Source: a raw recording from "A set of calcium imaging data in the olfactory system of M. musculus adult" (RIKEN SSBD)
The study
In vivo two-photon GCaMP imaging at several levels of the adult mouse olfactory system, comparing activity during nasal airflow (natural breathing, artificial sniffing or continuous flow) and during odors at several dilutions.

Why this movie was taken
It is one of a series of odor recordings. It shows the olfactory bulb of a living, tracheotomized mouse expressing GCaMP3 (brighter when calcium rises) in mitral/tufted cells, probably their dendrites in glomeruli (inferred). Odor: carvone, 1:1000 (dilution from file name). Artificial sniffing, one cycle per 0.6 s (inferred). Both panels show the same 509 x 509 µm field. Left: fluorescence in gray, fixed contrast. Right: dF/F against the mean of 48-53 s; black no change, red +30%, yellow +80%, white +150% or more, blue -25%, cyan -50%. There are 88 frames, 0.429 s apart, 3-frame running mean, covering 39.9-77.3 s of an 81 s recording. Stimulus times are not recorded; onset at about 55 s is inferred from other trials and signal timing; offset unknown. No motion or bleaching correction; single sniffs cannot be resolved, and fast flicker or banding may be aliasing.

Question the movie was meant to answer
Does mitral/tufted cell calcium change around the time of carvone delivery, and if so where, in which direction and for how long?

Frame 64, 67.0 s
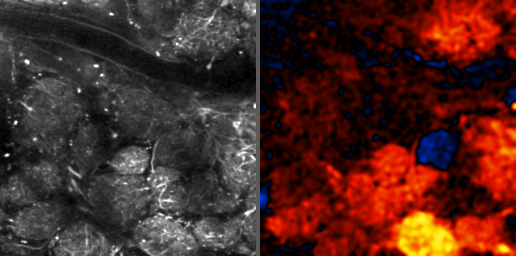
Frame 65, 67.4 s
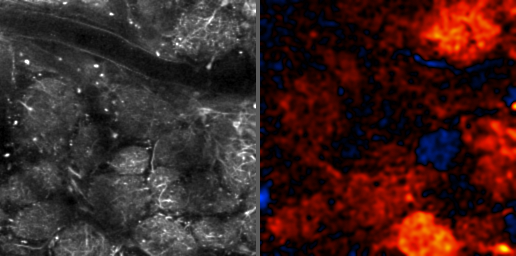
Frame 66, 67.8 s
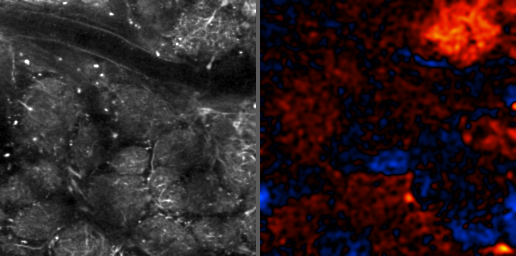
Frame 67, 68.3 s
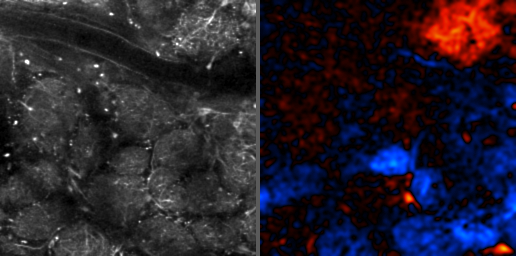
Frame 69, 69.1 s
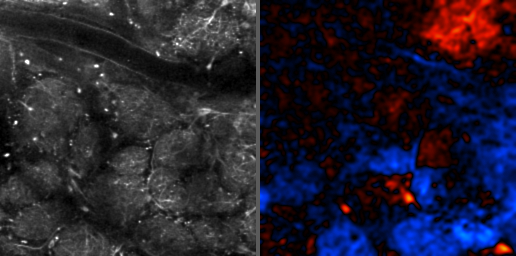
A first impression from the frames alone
A glomerulus switches on about 11 s into the response and outlasts the general collapse. Seen: it is nearly silent during peak carvone drive, rises along branches from about 66.1 s, reaches about 35%, is unaffected when the other glomeruli collapse at 67.4-67.8 s, and is still faintly raised at the end. The rise precedes the collapse, so it is hard to call an off response. Inference: slow recruitment, disinhibition, or a self-sustaining burst in electrically coupled tufted cells. The notes report variable late onset in repeats, not shown here.

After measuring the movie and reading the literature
One smell-processing unit switches on late, at unpredictable times
While most of its neighbours answered an odor at once, one unit of the mouse smell center stayed near background and then lit up as a whole about 7 or 11 seconds later in two of three repeats, and did not do so in the third; why is unknown.

What could not be tested comes first. There are no air-only trials, no change of odor duration, no valve times and no sensory-axon images, so neither odor-triggering nor mechanism is shown. A test of early suppression, run on rechecking, came out against it.

In the olfactory bulb each glomerulus gathers input from one receptor type and passes it to its mitral and tufted cells. Most responding glomeruli here brighten within a second or two of the inferred carvone onset (55 s), sag, and fall together at about 67.4-67.9 s. One glomerulus beyond the large vessel shows only 9-11% for ten seconds, no more than nearby haze. In trial 4 it then climbs to about 50% between 65.5 and 67.4 s and decays over about 3 s.

The burst occurs in 2 of 3 trials. In trial 6 it comes at 62.3 s, five seconds before the collapse, with the same footprint (map correlation 0.88), and has halved before the collapse. That is not an off response. In trial 5 there is no burst: the small rise near 67-69 s matches a second, offset-timed peak in trial 6. No comparable step occurs in 45 s of pre-odor recording.

Three parts of the first reading change. The amplitude is higher than 35%. The rise does not run along branches: all parts reach half-height within about one frame (0.16 s in trial 4, 0.48 s in trial 6). The signal peaks at the collapse and then declines.

Evidence against a tidy story: the glomerulus looks 6-9% below its surround early on, but is brighter, not darker, when compared with vessel lumen or a silent glomerulus, and the dip before the trial-6 burst is shared by its neighbours. Disinhibition thus has no support here. A bottom-left glomerulus rises along with the trial-6 burst, though it also rises without one in trial 5. Two bursts both landing in the odor window would happen by chance about 11% of the time.

The movie is a 3-frame running mean without projection. Averaging blurs times by about 0.43 s but cannot make a 30-SD event confined to one glomerulus. Excerpting matters more: the first 40 s of each recording are unseen, so spontaneous bursts there cannot be ruled out.

The source paper could not be opened. The nearest opened paper, PMC4219419, reports that 15 s odors recruit mitral cells late, with most peaks after 3 s. PMC8474650 reports 62 of 500 glomerular output measurements with complex dynamics. What remains is an abrupt whole-glomerulus burst with seconds of jitter, from one glomerulus: a new case of a known kind.

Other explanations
1) Spontaneous glomerular burst unrelated to odor, about 20%. For: over 4 s of jitter, absent in 1 of 3 trials, p 0.11. Against: none in 3 x 15 s before odor; PMC3578271 saw no spontaneous neuropil transients apart from deep breaths (different dye).
2) Late or fluctuating sensory input (odor build-up, flow change, receptor near threshold), about 15%. For: PMC8059884 finds glutamate input and M/T calcium highly correlated; in trial 6 a bottom-left glomerulus rises at 61.8 s, with the burst. Against: that glomerulus also rises at 63.1 s in trial 5 with no burst here and near 59.7 s in trial 4, so it is not a reliable partner.
3) Off response, about 3% for the two bursts; likely for the small rise at 67-69 s in trials 5 and 6, though falling surround light may add to it.
4) Motion, focus, vessel or display artefact, about 2%: drift is alike in the trial without a burst.
5) Glial or periglomerular signal: the M/T label is inferred in the record; not testable.

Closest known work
Nearest: PMC4219419 (opened), 15 s odor in mice, two-photon calcium. Same: long odor recruits new mitral cells, only about 25% of mitral and interneuron responses peak within 3 s, and some start 'even later during the stimulus'; tufted cells are fast and adapting. Differs: cell bodies. Left as new: a whole glomerular tuft rising as one within a frame, with over 4 s of jitter and one failure in three trials.
PMC8474650 (opened): glomerular M/T output; 62 of 500 measurements show complex dynamics (slow increase, polarity change, on-off, suppression) not seen in input. Differs: repeated odor pulses 6 s apart; no abrupt burst after 7-11 s described.
PMC8059884 (opened by passage): slow 'facilitating' glutamate rises over 2-4 s odor, matched by M/T calcium.
PMC3578271 (opened by passage): off responses in juxtaglomerular neurons, verified with three durations.
PMC3610170 (opened by passage): 10 s odor; M/T dynamics 'relatively simple' under anesthesia, a contrast.
PMC4585128 (opened by passage): 30 s odor habituation; no late recruitment in the passages read.
PMC13116878 (opened by passage): stable basal activity, not bursts.

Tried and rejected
Off response (rejected for trial 6, unlikely for trial 4). Early suppression and a specific dip before the trial-6 burst (claimed in my first draft, withdrawn). Spread along branches; the small middle-first order is below one frame and not claimed as propagation. Trial 5 as a small burst (withdrawn; offset component). Drift, repeated frames, saturation. First tile scan too noisy, replaced by the patch scan. The between-trial difference map does not make this glomerulus uniquely variable: mean extreme 0.26-0.28 is about the 95th percentile of all other pixels. Searches on long-lasting depolarization, spontaneous events, disinhibition and astrocytes gave no closer match.

